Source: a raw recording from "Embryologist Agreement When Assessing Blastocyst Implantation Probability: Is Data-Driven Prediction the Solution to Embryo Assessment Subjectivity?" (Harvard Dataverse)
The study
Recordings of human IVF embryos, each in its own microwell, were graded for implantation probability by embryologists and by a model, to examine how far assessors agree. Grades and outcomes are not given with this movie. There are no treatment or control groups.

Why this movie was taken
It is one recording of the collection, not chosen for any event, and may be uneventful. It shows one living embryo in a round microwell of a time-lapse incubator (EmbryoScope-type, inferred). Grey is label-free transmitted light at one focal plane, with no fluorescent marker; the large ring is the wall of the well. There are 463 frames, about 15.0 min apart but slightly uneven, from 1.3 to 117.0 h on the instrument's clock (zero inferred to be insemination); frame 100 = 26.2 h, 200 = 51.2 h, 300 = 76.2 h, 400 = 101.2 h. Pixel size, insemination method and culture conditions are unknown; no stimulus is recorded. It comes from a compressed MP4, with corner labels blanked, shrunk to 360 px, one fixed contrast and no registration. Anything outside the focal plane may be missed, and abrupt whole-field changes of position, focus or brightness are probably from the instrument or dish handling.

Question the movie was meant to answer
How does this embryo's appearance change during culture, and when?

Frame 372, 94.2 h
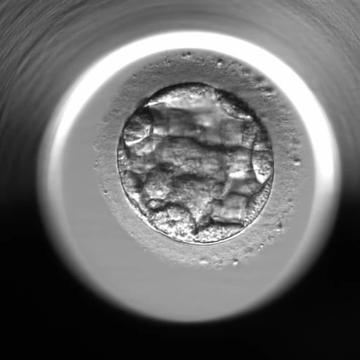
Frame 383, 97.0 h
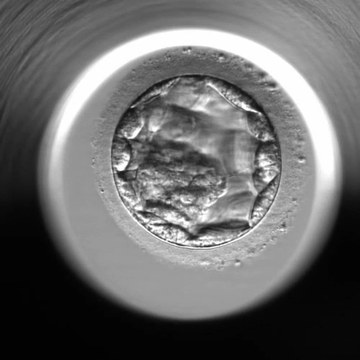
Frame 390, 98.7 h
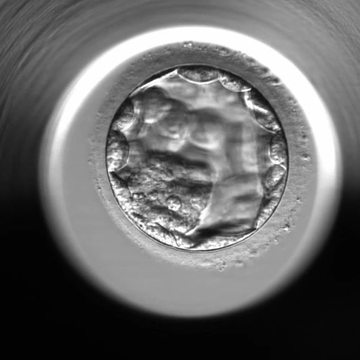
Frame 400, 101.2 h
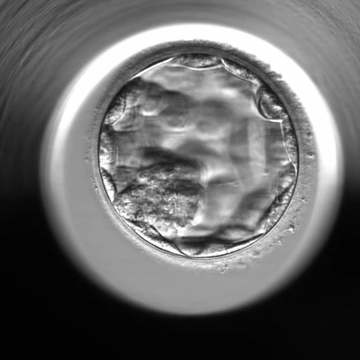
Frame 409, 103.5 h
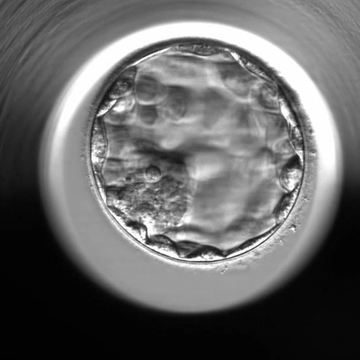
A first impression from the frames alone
The zona apparently loses volume, rather than only stretching. Frames: from about 91 to 99 h the embryo widens into the coat while the coat's outer edge scarcely moves. The outer edge moves outward only later, when little coat thickness is left. Inference: rough spherical-shell estimates from the sheets put shell volume at about half or less of its starting value by 103-105 h. Pure stretching of an incompressible shell would conserve volume. Water squeezed from a hydrated gel, or proteolysis by the embryo, could explain the loss. The rim looks thicker again during the 110.2 h contraction. That favours reversible water loss, unless a gap opened under the coat.

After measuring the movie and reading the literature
Human embryo's coat loses volume as embryo expands
In the three recordings where a human embryo swelled against its jelly-like coat, the coat thinned more than stretching alone should allow (strongly in one, moderately in two, assuming a round shell), and in one of them part of the thickness came back within a frame of a sudden deflation; whether water was squeezed out is not tested.

What could not be tested comes first. These are single-plane recordings, so equal stretch along the unseen axis is assumed, and no experiment here separates water loss from digestion.

Until about 94 h the embryo sits in a thick granular coat about 26 px deep, and shell volume is unchanged between frames 340 and 372 (6.78e5 both). Once the blastocyst fills the zona, the inner face moves out faster than the outer. By frame 404 hand contours give 0.62 of the starting volume, with an error interval clear of the start; tracked outer particles with automated thickness give 0.58. At frame 394 both say about 0.8, but the contour interval overlaps the start. Later values, 0.3-0.5, are rough. The first reader's volume claim holds under the spherical assumption. The claim of a still outer edge does not: it had moved about 7% by 99.7 h, partly hidden by drift. The coat compacts more on its inner side.

The fall appears in 3 of 3 expanding embryos, counting this one: GEOQ_374 reaches 0.76 and ITWO_840 0.84, from partial sectors. XPPH_1178 hardly expands and looks unchanged, by eye only.

Is the loss reversible? Clear in 1 of 3. GEOQ went 0.76, 0.91, 0.76 through a sudden collapse and refilling. ITWO's change is within error, although 15 of 15 patches moved in a depth-graded way. In the main movie the 110 h re-thickening is contradicted: hand picks rise, automated thickness falls. Even in GEOQ, during the collapse the outer 6 px moved almost rigidly and the extra thickness lay in the inner part, so a gap under the coat is possible (25%); the close-up shows none, and texture moves smoothly on refilling.

Water squeezed from a gel is my best reading, at 60%. One measurement goes against it: integrated rim brightness fell to 0.66 at frame 404, near what unchanged density predicts and below what retained solids predict, though it is uncalibrated. Erosion may contribute. Off-equator sectioning of a sphere leaves ring area unchanged, so simple focus shift could not create the fall; unequal stretch in depth could.

The record does not mention this and the paper was not available. Zona thinning in human blastocysts is documented (PMC11595650); water loss from compressed pig oocyte zona is published (PMC7979617). New is only the volume followed through natural expansion in three embryos. Focal stacks, and collapses across the 143 movies, would decide it.

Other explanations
1. Erosion or dissolution as the main cause (about 20%; as a contributor about 35%). For: falling integrated brightness; larger loss late in KOPC; published mechanism (PMC12985992 introduction). Against: GEOQ reversal; surface particles stay.
2. Constant-volume stretching plus optical or geometric bias (about 15%). For: one focal plane; dark halo of 2-4 px at the inner edge; modest loss in GEOQ and ITWO; overlap of intervals at f394. Against: KOPC f404 by two partly independent methods (0.62, 0.58), rim still about 10-12 px. Off-equator section of a spherical shell keeps its annulus area (geometry), so simple defocus depth cannot do it; unequal stretch along the unseen axis could, but would have to be large.
3. Gap under the coat mimicking the GEOQ re-thickening (about 25%). For: the rigid outer layer and jump in displacement at f449-451; few deep patches tracked (2 of 13 at 8 px, f450). Against: no gap seen at f451; graded motion of texture f451-453.
4. A soft residual outer layer, rather than zona proper, is what compresses (about 10%). Against: compaction is stronger on the inner side.

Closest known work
Nearest: PMC7979617 (opened in passages). Porcine oocytes compressed or indented lose zona volume, read from mid-plane contours as fluid outflow from a poroelastic gel, with some recovery. Same: zona volume loss and proposed mechanism. Differs: pig, oocyte, external load. Left as new: following shell volume through natural expansion in 3 human blastocysts, and one collapse with partial return.
PMC11595650 (opened in passages): 2184 human blastocysts; zona thickness falls about 50-55% from blastulation to biopsy while total area rises 69-80%. Same: thinning. Differs: no shell volume or reversal in the passages read.
PMC12985992 (opened in passages): human zona thinning; names mechanical pressure and proteases. No volume test in the passages read.
PMC10538025 (not opened): abstract only, zona thinning and implantation.
From memory, not found in searches: mouse hatching mechanics treating the zona as an elastic shell.

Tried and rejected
Phase-correlation registration was dominated by static illumination; contour areas and marker distances were used instead. Automated KOPC thickness after f416 disagrees with hand picks, so neither supports a claim about 110 h. A pale line in the GEOQ f450 panel of a check came from averaging three frames across the collapse; single frames lack it. GEOQ f461 (V/V0 0.54) is withdrawn: the thickness entered, 8.5 px, was read by eye, whereas the automated value was 10.8 px with IQR 6.1-28.4. A shell-volume estimate from PMC11595650 means needs an assumed radius and was abandoned. Three-frame averaging was used for KOPC unwraps and thickness; it blurs edges by about the per-frame motion, under 1 px during this slow expansion (inference). GEOQ and ITWO thickness and tracking used single frames.

